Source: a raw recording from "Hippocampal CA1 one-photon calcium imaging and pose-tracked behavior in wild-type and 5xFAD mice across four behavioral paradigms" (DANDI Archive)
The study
The collection images dorsal CA1 in freely moving wild-type and 5xFAD mice in open-field and contextual fear tasks, to ask how cells represent place, movement, objects and context across days, genotypes and treatments.

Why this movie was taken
It is one of many recordings, not chosen for its content. A 7-month-old male wild-type mouse explores a round 98 cm arena with black floor stripes of different widths, first of two sessions; no drug is listed. Virally expressed GCaMP6s brightens as calcium rises in active neurons; it is imaged by head-mounted miniscope through a GRIN lens. Left: fluorescence, fixed contrast. Right: local dF/F above each pixel's 30th percentile, diffuse background removed, black 0 to white +19.7%; field-wide changes show only on the left. The 59.44 s clip begins 309 s into the session; 178 frames, each averaging 10 raw frames (about 0.33 s); 2.53 µm per pixel. Rigid motion correction was applied; compression leaves blocky texture. The animal is not shown. Scored behaviour: speed about 1-3 cm/s until 36 s, then 5-26 cm/s; rearing 0-1.9, 9.6-15.3, 26.4-33.6, 39.4-40.7, 55.4-56.0 s; narrow stripe 43.0-43.7, 45.4-47.1 s; centre zone 41.4-49.8, 57.7-59.3 s, otherwise by the wall.

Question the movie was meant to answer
Which CA1 cells change in calcium signal, when and where in the field, and does this relate to the mouse's movement, rearing or position?

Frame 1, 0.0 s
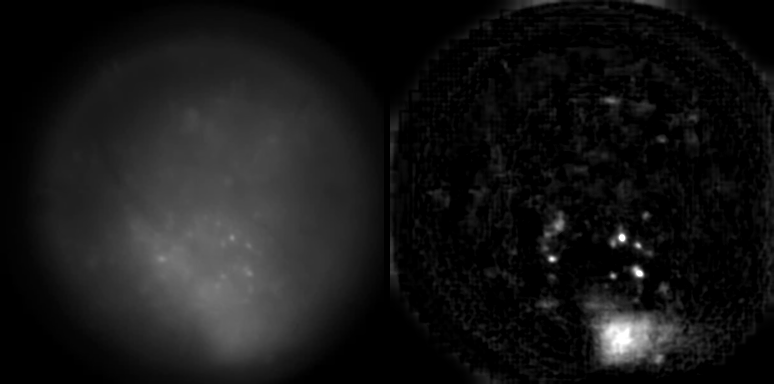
Dorsal CA1 is a thin sheet of pyramidal neurons that receives CA3 and entorhinal input while local interneurons hold most cells silent. A pyramidal cell that fires a burst admits calcium through voltage-gated channels; GCaMP6s brightens within a few hundred milliseconds and fades over a second or more, so a soma's flash is usually a smeared record of a burst. The CAG promoter used here is not confined to pyramidal cells, so interneurons and some astrocytes may also glow [PMC8426581]. In other work, many pyramidal cells fire as place cells, and speed or rearing can modulate them. Here the test is whether particular cells switch on as this wild-type mouse goes from slow wall-side behaviour with rearing to faster runs into the centre.

At the start the mouse is rearing by the wall, and CA1 activity is sparse: about half a dozen compact, soma-sized spots stand clearly above their own baselines, clustered in the lower-central field, with fainter neighbours. Most of the field is quiet, or its cells are unlabelled or out of focus. Near the lower edge, a diffuse patch many cell widths across is also raised; it is probably pooled out-of-focus cells and neuropil, though blood flow or tissue movement could contribute. A single frame cannot show whether these signals are rising or decaying, so no link to rearing can be drawn yet.

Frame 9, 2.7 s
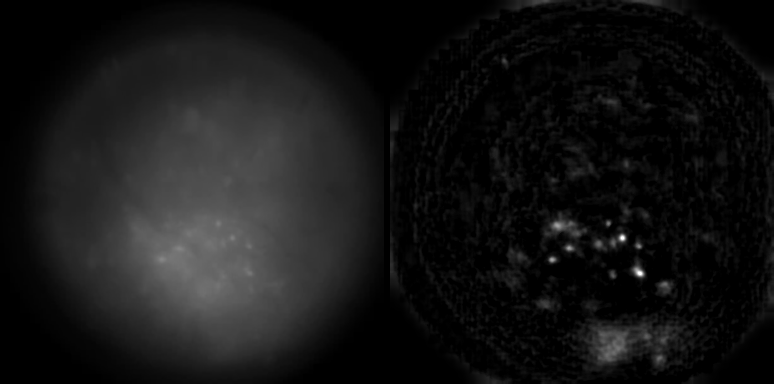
CA1 activity is being partly handed over. The large diffuse patch near the lower edge was decaying: it is already weaker by 1.0 s and falls steadily to a faint remnant. A decline over seconds fits pooled GCaMP6s signal from out-of-focus cells and neuropil after firing drops, though slow blood-flow change remains possible. The nearby somata stay sharp, which argues against a shift in focus of the whole field.

Meanwhile the two brightest cells stay well above baseline throughout, longer than one brief burst would easily explain, so they are probably firing repeatedly. A softer, probably deeper source beside the lower one rises to about 1.7 s and then eases. By 2.4-2.7 s several small cells have switched on between the left cluster and the central bright cell, and one just above that cell.

The rear ended at 1.9 s. The patch was fading before then, so the rear's end did not start its decline; the new cells appear afterward, but one coincidence cannot establish rearing or posture coding.

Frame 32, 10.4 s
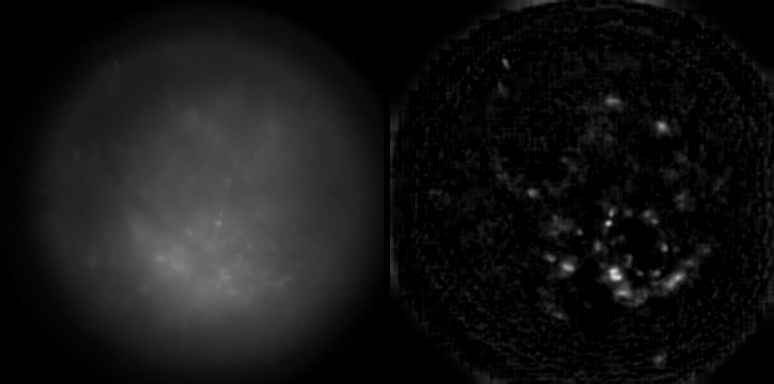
Activity passes between neighbouring CA1 territories in steps, not as scattered independent flashes, but not as one smooth front either. At about 3-5 s a diagonal chain of cells from the left cluster to the central group lights almost together, while the two earlier bright cells weaken. By 6.7-7.7 s the chain is fading and an arc below it has switched on, its lowest part first (from about 4.7 s) and its left limb next. By 10.4 s the arc also reaches rightward and two adjacent cells at its left end are bright, leaving a partial ring around a quiet core, though local background removal may exaggerate that darkness.

In other work, synapsin-driven viral GCaMP expression produced CA1 calcium micro-waves, 200-300 µm across and moving at 5-25 µm/s [PMC11265795]. A related local excitability disturbance is possible here, but the onsets fit no single direction or speed, so shared input to successive patches is as likely. Place coding is a weaker explanation, since CA1 place cells show no topographic clustering [PMC12933062] and the mouse barely moves.

The arc preceded the 9.6 s rear, so rearing did not start it. Two cells farther up stand out by 10.4 s, but were already faintly raised before the rear.

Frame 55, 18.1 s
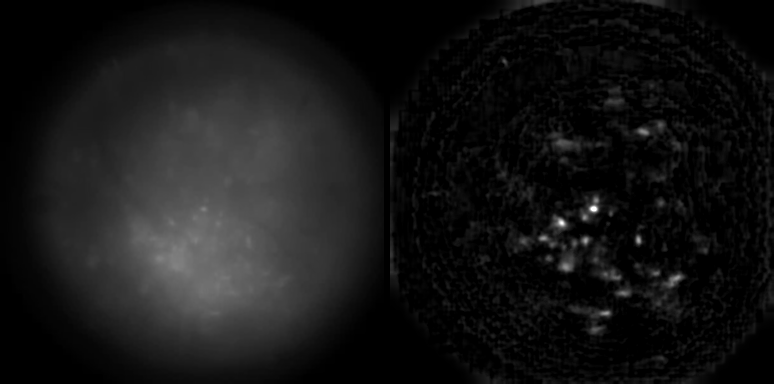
CA1 shifts from stepwise recruitment of neighbouring patches to more scattered activity, in which neighbouring cells keep separate schedules. The arc fades largely in place: its bright left pair weakens by 18.1 s, while its right end stays raised throughout, so cells there probably keep firing or clear calcium slowly. Left-cluster cells take turns at 11.8-13.1 s, one cell below the arc comes on by 13.1 s, and another inside the formerly quiet core peaks near 17 s, so that core was not permanently silent tissue. No front continues outward, so nothing in this interval needs a micro-wave.

By 18.1 s the left-to-central territory that carried the earlier chain is active again, perhaps a renewed local rise in excitability. An upper central cell brightens about 13.4 s, nearly 4 s into the rear, dims, then returns at about 17 s, almost 2 s after the rear ended at 15.3 s, so it is not simply rearing-locked. Speed stays low throughout, making locomotion an unlikely driver. The faint stretched patches farther up could be residual tissue motion.

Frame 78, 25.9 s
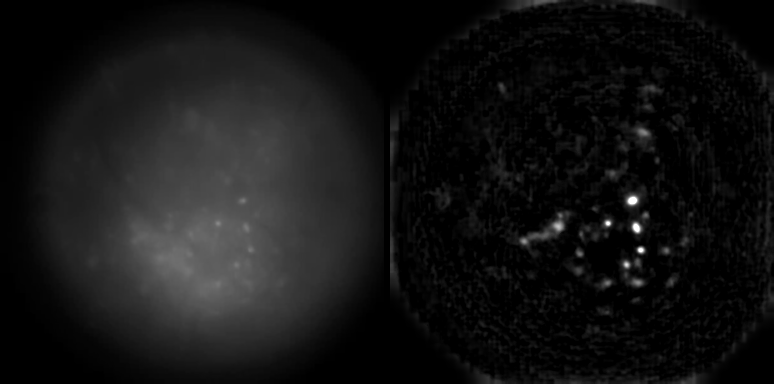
CA1 activity shifts from the left-to-central territory to a column of neighbouring cells on its right side, which runs straight through the core that was quiet at 10.4 s. As the central cells fade by 20.8 s, the column is recruited piecemeal: one cell is already raised at 18.1 s, others join by 19.5-20.8 s, and two become very bright by 22.2 s. They remain bright to 25.9 s, suggesting repeated firing or slow calcium clearance rather than single bursts. A cell above them switches on strongly between 23.2 and 24.5 s; smaller cells then brighten left of the column, leaving a second quiet core about 80 µm from the first. Cells in this second core were lit at 4-5 s, so quiet here means a pause, not absent labelling.

The long overlap and uneven order argue for patchy network excitability more than a travelling wave. At the left, a continuous band forms by 22.2 s and persists, probably from overlapping out-of-focus cells or processes.

The mouse stays slow, by the wall and not rearing throughout, so neither faster running nor rearing explains the switch. The recruitment also precedes the 26.4 s rear.

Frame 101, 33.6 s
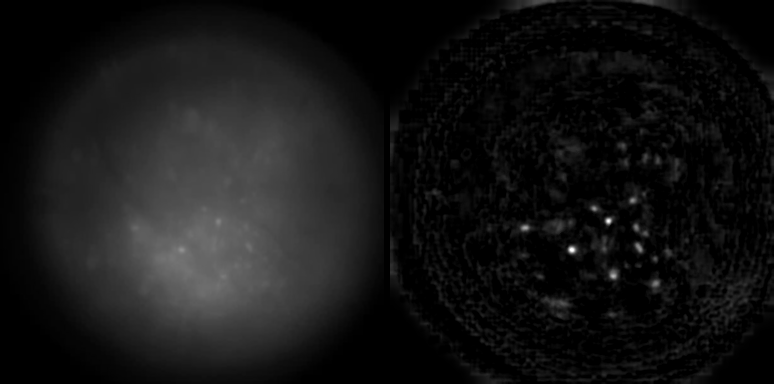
CA1 activity breaks up from the bright right-hand column into a looser set of cells on separate schedules. The column's top two cells dim gradually from 25.9 to 33.6 s, too slowly for the decay of one burst, so their repeated firing is probably tapering. A cell to their right flares at 26.2-26.9 s, then fades. Several weaker cells farther up join between 28.5 and 30.9 s, while the central cell nearly switches off at 29.6 s and recovers by 30.9 s. A cell to its left, weakly raised from 27 s, jumps at about 30 s and stays bright; another appears at the second quiet core's lower margin by 32.2 s.

This scattered order gives no sign of a travelling wave, although patchy network excitability could still link neighbours. The left band separates into spots, supporting overlapping sources.

Rearing spans 26.4-33.6 s, yet cells rise and fall at different times within it, giving no common rearing response. The right-hand flare starts at or just before rear onset and its cell was already faintly active, so the rear did not clearly trigger it. The upper central cell that lit about 4 s into the previous rear lights again here at 30.6 s, also about 4 s in; that is suggestive, but it was also bright outside rearing at 17-22 s.

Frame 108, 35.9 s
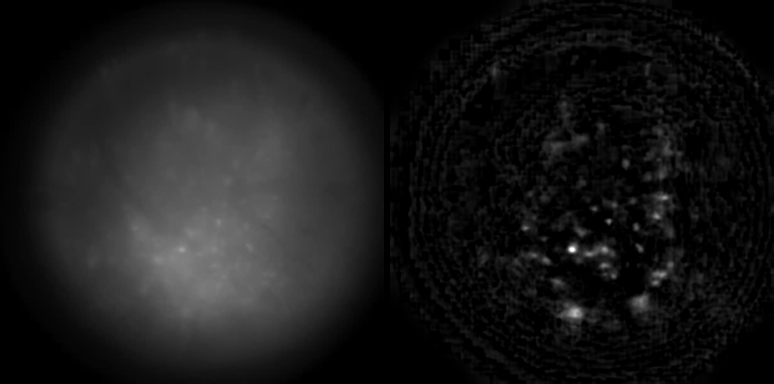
CA1 brightens as a whole while a second, broader set of cells joins in and the cells of the previous interval wind down. From about 34 s fluorescence climbs across the entire field, far from the active cells as well, and is roughly a fifth higher by 35.9-36.3 s. This could be neuropil and astrocyte calcium rising with arousal, or blood flow, altered light or tissue position; fluorescence alone cannot separate them.

After the rear ends at 33.6 s, a cell in the second quiet core, already faint, brightens by 33.9-34.3 s. Between 34.3 and 34.9 s, diffuse sources appear along the right flank and beside several existing cells. Two soft patches below the group, the left already faint, then build to 35.9 s, while the upper central and right-hand column cells dim. The left-central cell stays bright, probably still firing repeatedly.

Near-synchronous recruitment at separated sites suggests a shared rise in input or arousal more than a travelling wave. It begins more than a second before the faster running at about 36 s, so running speed did not trigger it, though run preparation or the return from rearing could contribute. A slight tissue shift could contribute to the blurred flank, but the sharp, stationary somata argue against a large focus change.

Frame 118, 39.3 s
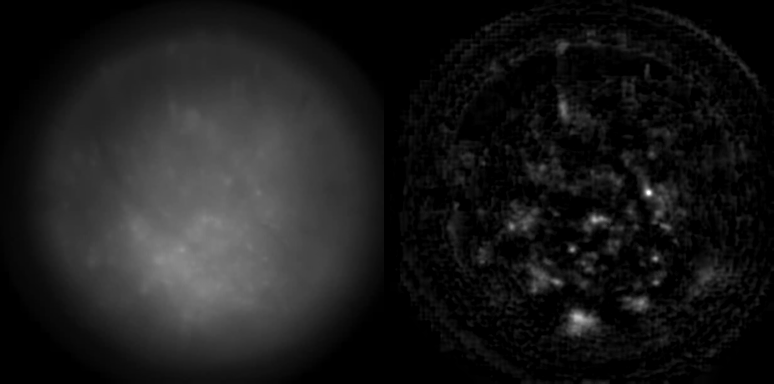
CA1's background signal keeps climbing as the mouse speeds up along the wall, while its individual cells follow no common pattern. Field-wide fluorescence reaches about 30% above its slow-phase level by 39 s, so a tissue-wide change does accompany running, but it began before the run and may be neuropil, glial, vascular or optical. The long-active left-central soma fades steadily from 36.9 to 39.3 s, so its sustained firing is probably ending. Just above the central group, a small cluster brightens by 36.6 s; its activity passes from a right-hand to a left-hand member by about 38.3 s. The two soft lower patches also separate: the right one peaks at 36.6-36.9 s then weakens, while the left dips and is strongest at 39.3 s. If arousal lifts the background, it does not dictate which local sources are active.

Between 38.6 and 39.3 s a compact soma on the upper right flank switches on sharply, as expected of a burst. Its onset just precedes the 39.4 s rear and comes over 3 s after running began. A place field is possible now that the mouse is moving, but one pass cannot show it. The faint diffuse flank and left patches may be neuropil or running-related tissue motion.

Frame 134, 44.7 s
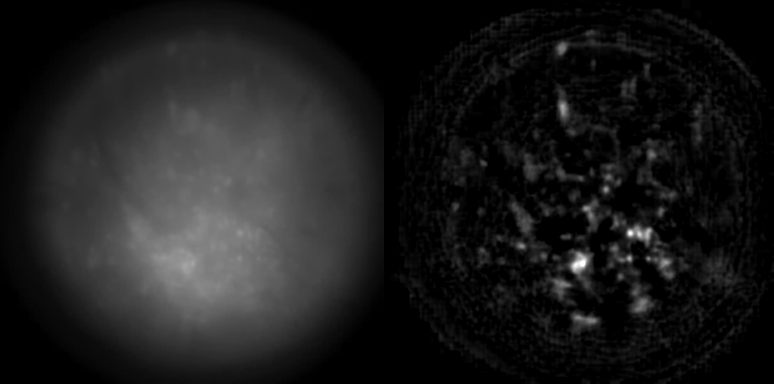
CA1 hands activity from the upper right flank to a central pair, then adds a right-central group as the mouse runs into the centre zone. Between 39.3 and 40.3 s two touching sources brighten strongly. The upper member is stronger at first, but the lower takes over by 43.0 s. They stay high to 44.7 s, so these cells probably fire repeatedly, one after the other. Their onset falls near or within the 39.4-40.7 s rear, but they outlast it by 4 s and precede centre entry at 41.4 s, so neither is a simple trigger.

The flank soma is joined by a neighbour above it, then both fade by about 43 s; the two lower-left patches also weaken.

From 43.0 s small right-central cells come on, and by 44.7 s a row of them is bright, also visible as spots in the raw fluorescence. This starts after centre entry and around the narrow-stripe crossing (43.0-43.7 s), but strengthens after it. Place-related firing is therefore plausible, though one pass cannot separate it from speed or another local excitability wave.

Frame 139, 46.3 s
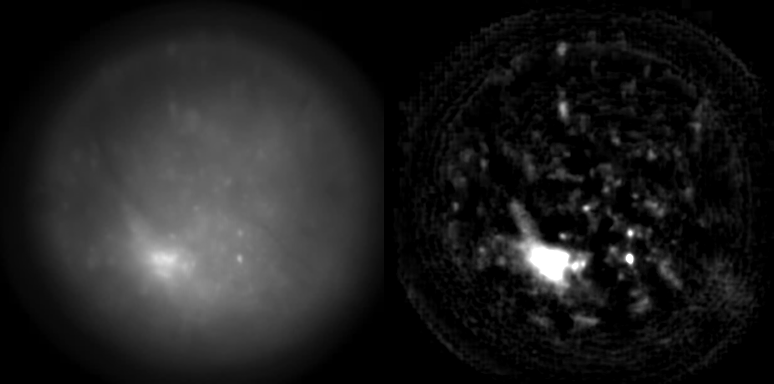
A compact territory of CA1 just left of the central pair erupts into strong, near-simultaneous activity. Small sources there join up by 45.7 s, then a patch roughly 100 µm across, many cell bodies wide, brightens within about 0.6 s and is obvious in raw fluorescence too. This speed and size suggest a local population burst, with neuropil and out-of-focus cells adding to the glow. The left band brightens with it, perhaps as connected processes or scattered light. Because the dF/F display saturates, the patch's growth need not be lateral spread. A slow micro-wave could be starting, but this onset is more abrupt than the earlier sequence.

Meanwhile the right-central row narrows to two sharp somata, the lower rising from 45.0 s, while their neighbours and the central pair dim. Focus therefore held.

The burst falls within the narrow-stripe crossing (45.4-47.1 s) in the centre, but the first crossing brought no such event, and such clustered recruitment is unlike ordinary place coding.

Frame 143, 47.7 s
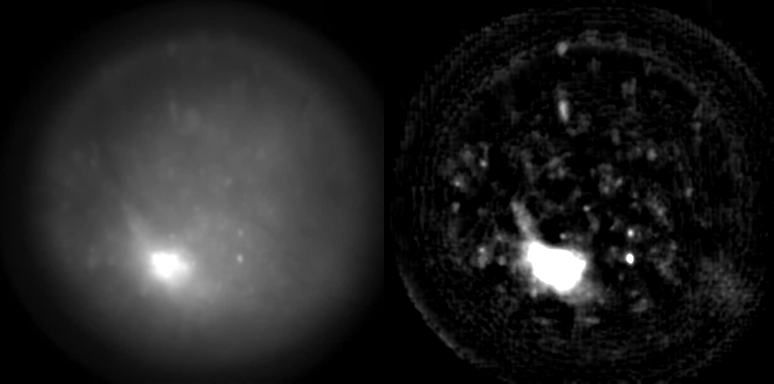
The CA1 population burst keeps building and recruits more tissue, instead of decaying like one synchronous volley. Its core continues to brighten in raw fluorescence about 2 s after onset, reaching the display limit from about 47 s, so many cells are probably still firing or joining in. The active territory extends toward and below the central pair, by roughly 50 µm in 1.4 s, and merges with that pair by about 47.4 s, while its upper and left edges barely move. The raw signal beyond the saturated core rises later with distance in that direction, so display saturation alone is an unlikely cause. This lopsided growth, near 40 µm/s, makes a slow local calcium wave likely after an abrupt start, though glow from deeper cells could still enlarge the edge. Because the CAG promoter can also label astrocytes, glial calcium may add to it.

The left band brightens only modestly, in step with the core, so light scattered from the core remains a possible explanation for it. The two right-central somata stay sharp and active, but small cells just above the patch fade, perhaps through local inhibition or stronger background subtraction.

Growth continues after the mouse leaves the narrow stripe at 47.1 s, so the stripe does not sustain it.

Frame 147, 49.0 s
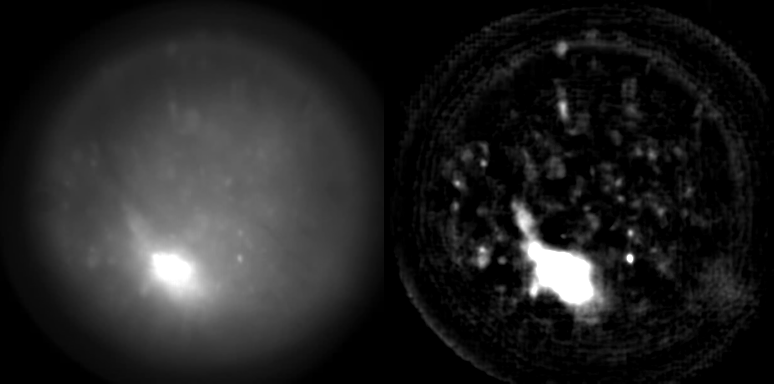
The CA1 calcium wave keeps advancing while the cells behind it are still mostly lit. The active territory's far margin moves away from the left band, below where the central pair lay, by roughly 45-50 µm in 1.3 s, while its upper margin stays put. Bright tissue in raw fluorescence extends the same way, so recruitment is probably still under way. At the left end, recruited first, raw fluorescence has just begun to ease; the core is clipped by the display, so whether it is still rising cannot be read.

The pace, about 35-40 µm/s, is above the 5-25 µm/s reported for CA1 micro-waves after synapsin-driven viral expression [PMC11265795] and overlaps the slow end of cortical spreading depolarisation, 2-9 mm/min or 33-150 µm/s [PMC5602748]. Its small extent so far and the unaffected right-central soma favour a local wave, but calcium alone cannot exclude depolarisation or an astrocytic contribution.

A small source at the patch's lower-left corner stands out from 48.0 s, and the left band brightens mid-length by 49.0 s, suggesting its own active cells or processes. The mouse remains in the centre, off the narrow stripe and not rearing; neither stripe contact nor rearing sustains the spread.

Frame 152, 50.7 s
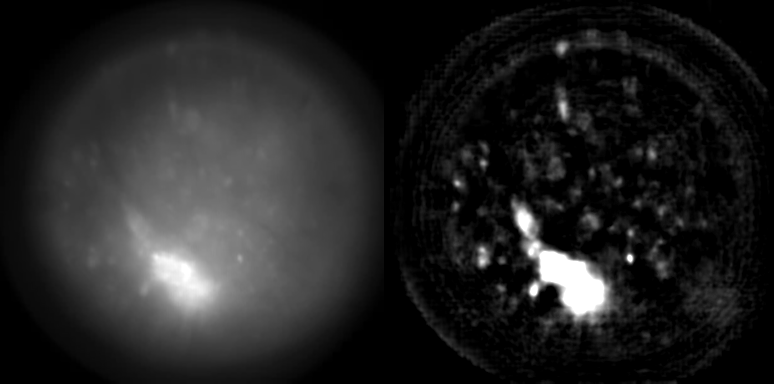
The CA1 calcium wave now shows recovery behind its front: cells recruited first quieten while the far side stays active. The left end has lost nearly half of its raw rise by 50.7 s and the core has started to dim, so those cells are probably firing less as their calcium clears. The dark notch that opens at the patch's lower-left margin is mostly produced by local background subtraction, because raw fluorescence there is still high when it appears. The far margin advances roughly 25-30 µm by about 50.0 s, then nearly stalls, perhaps held by inhibition or less excitable neighbours.

The growth is one-sided, recovery starts within about 5 s, and nearby sources stay active. This weakens the spreading-depolarisation alternative, described as expanding concentrically and leaving neural depression [PMC11265795].

The neck joining the left band to the patch thins and breaks into spots, while the band's middle source brightens and the lower-left source stays lit. These keep their own schedules, as separate active cells would. The lower right-central soma stays sharp but weakens slightly.

The mouse leaves the centre at 49.8 s, near the stall, but dimming at the left end had already begun, so that exit did not start the recovery.

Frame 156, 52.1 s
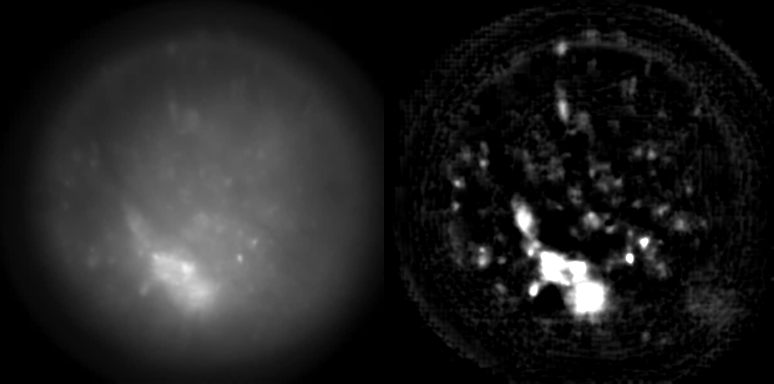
The CA1 calcium wave has stopped spreading, and the active territory breaks into groups of cells as it recovers, broadly in the order it was recruited. In raw fluorescence the first-lit left end is below half of its rise by about 51 s and the core by about 52.1 s, whereas the far lobe is not there yet; most places stay above half for around 4 s. That fits cells each firing for a similar time, or similar calcium clearance, rather than one shared switch-off. A dim gap one or two cell bodies wide opens inside the patch by 51.0 s and widens to 52.1 s, the link to the far lobe thins, and that lobe's inner side retracts by roughly 25 µm while its outer margin stays put. Background subtraction may sharpen these gaps.

A sharp right-central soma switches on by 51.4 s and brightens to 52.1 s, up and to the right of the one still active. No front reaches it, so independent firing is likelier than wave recruitment. It starts over 1 s after centre exit, and its neighbour persists across that exit, weakening a centre-specific explanation for this group. Neither rearing nor stripe contact coincides.

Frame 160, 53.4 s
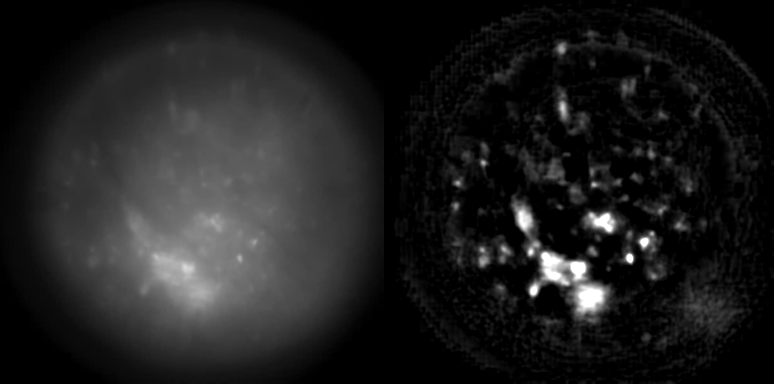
CA1 ignites a second, smaller group of neighbouring cells while the micro-wave territory keeps recovering. Above the patch, one faint source is joined by others at 52.4 s. By 52.7 s at least three touching, soma-sized sources are bright, visible in raw fluorescence too, and they hold to 53.4 s. An abrupt rise followed by a plateau suggests a shared burst with continued firing or slow GCaMP6s decay. Dark tissue several cell bodies wide separates them from the patch, so no visible front reached them; shared input or local excitability is likelier, though background subtraction could hide a weak link.

Within the old territory, the far lobe dims and shrinks from its edges, and the left part becomes patchy. One compact source between them stays bright, strengthening the view that recovery differs cell by cell. The right-central pair also persists.

The mouse runs by the wall throughout without rearing or touching the narrow stripe, so no scored transition explains the new onset.

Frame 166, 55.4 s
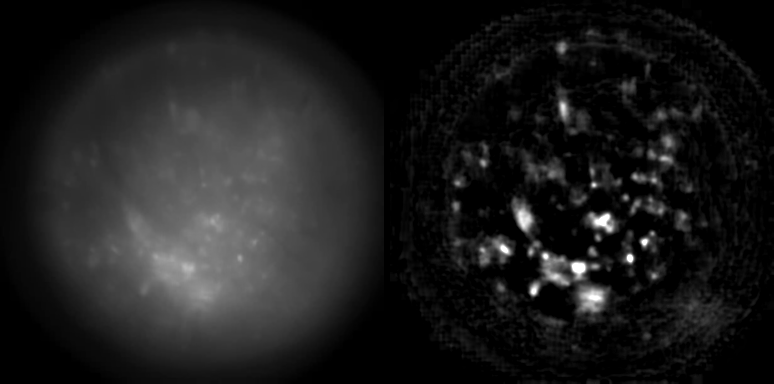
CA1 is shifting from clustered bursting to weaker, more distributed firing while the micro-wave territory keeps recovering. Its left part turns mottled and the far lobe fades almost in place from 53.7 s, so calcium is probably clearing throughout rather than being passed on. The decline is too slow for one burst and suggests tapering firing plus slow GCaMP6s decay. A compact soma between the two stays bright, as does the newer group above, so neither follows the patch's decay.

From about 54.1 s, several weak sources brighten on the right flank, with others farther up joining by 55.1-55.4 s. This could be another slow local recruitment, but some were already faint and their stretched shapes leave room for slight tissue motion. Far to the left, one soma sharpens gradually from 54.4 to 55.4 s, with no front reaching it, so it is probably firing independently.

Both onsets precede the 55.4 s rear, so rearing did not start them.

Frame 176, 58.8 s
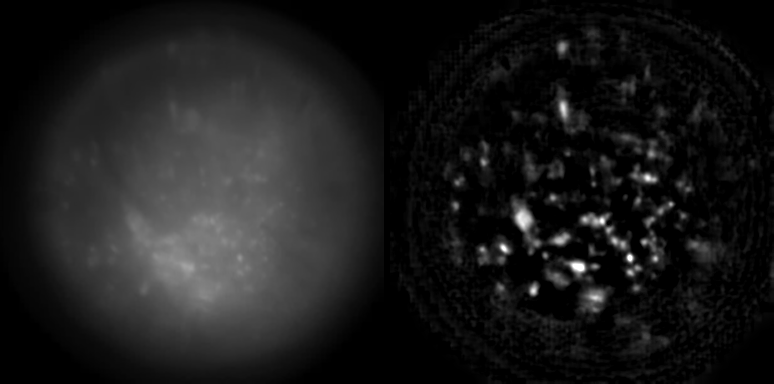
CA1 recruits a new chain of neighbouring cells while the older micro-wave territory continues to quieten. The newer upper group broadens by 57.1 s, and cells on its lower-right side brighten. By 57.8 s others fill the roughly 100 µm gap to the persistent right-central soma, while another comes on just below that soma by 57.1 s. Small separate spots also appear in raw fluorescence, so these are probably individual somata. The group's first cells dim as the chain forms, which suggests another slow local wave. However, recruitment near both ends fits shared excitability equally well.

The upper right-central soma gains bright neighbours by 56.1 s, then this cluster fades by 58.8 s. The old patch and far lobe weaken too, and a new source appears left of the upper group at 58.8 s.

The right-central flare overlaps the 55.4-56.0 s rear, but one coincidence shows no rearing response. Chain recruitment begins before centre entry at 57.7 s, so entry did not trigger it.

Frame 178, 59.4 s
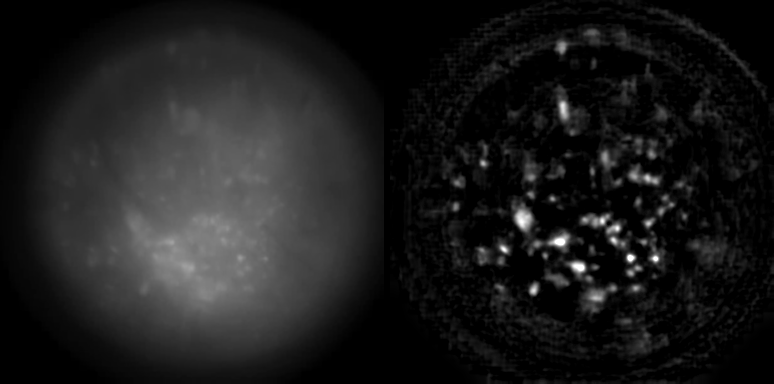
CA1 ends the clip with individual cells igniting while the chain of neighbours begins to loosen. A soma just right of the persistent right-central one, faint at 58.8 s, becomes sharp and bright by 59.1 s and stays so, as expected of a fresh burst. Left of the upper group, the source first noted at 58.8 s strengthens steadily to 59.4 s. These near-simultaneous rises on opposite sides of the chain favour separate firing or shared input over a travelling front. The old patch and far lobe keep fading, so their calcium is probably still clearing, while field-wide fluorescence is still about a quarter above its slow-phase level. A weak streak farther up appears as the field's edge shifts, so it may be tissue motion.

Both cells strengthen over 1 s after centre entry at 57.7 s, so place-related firing is possible but untested. Across this clip, the clearest organisation is local clustering and handover between neighbours. The nearest thing to a repeated behavioural link is one upper central cell that lit about 4 s into both long rears, but it also fired outside rearing and not in the short rears; repeated visits and rears would be needed to test any link.

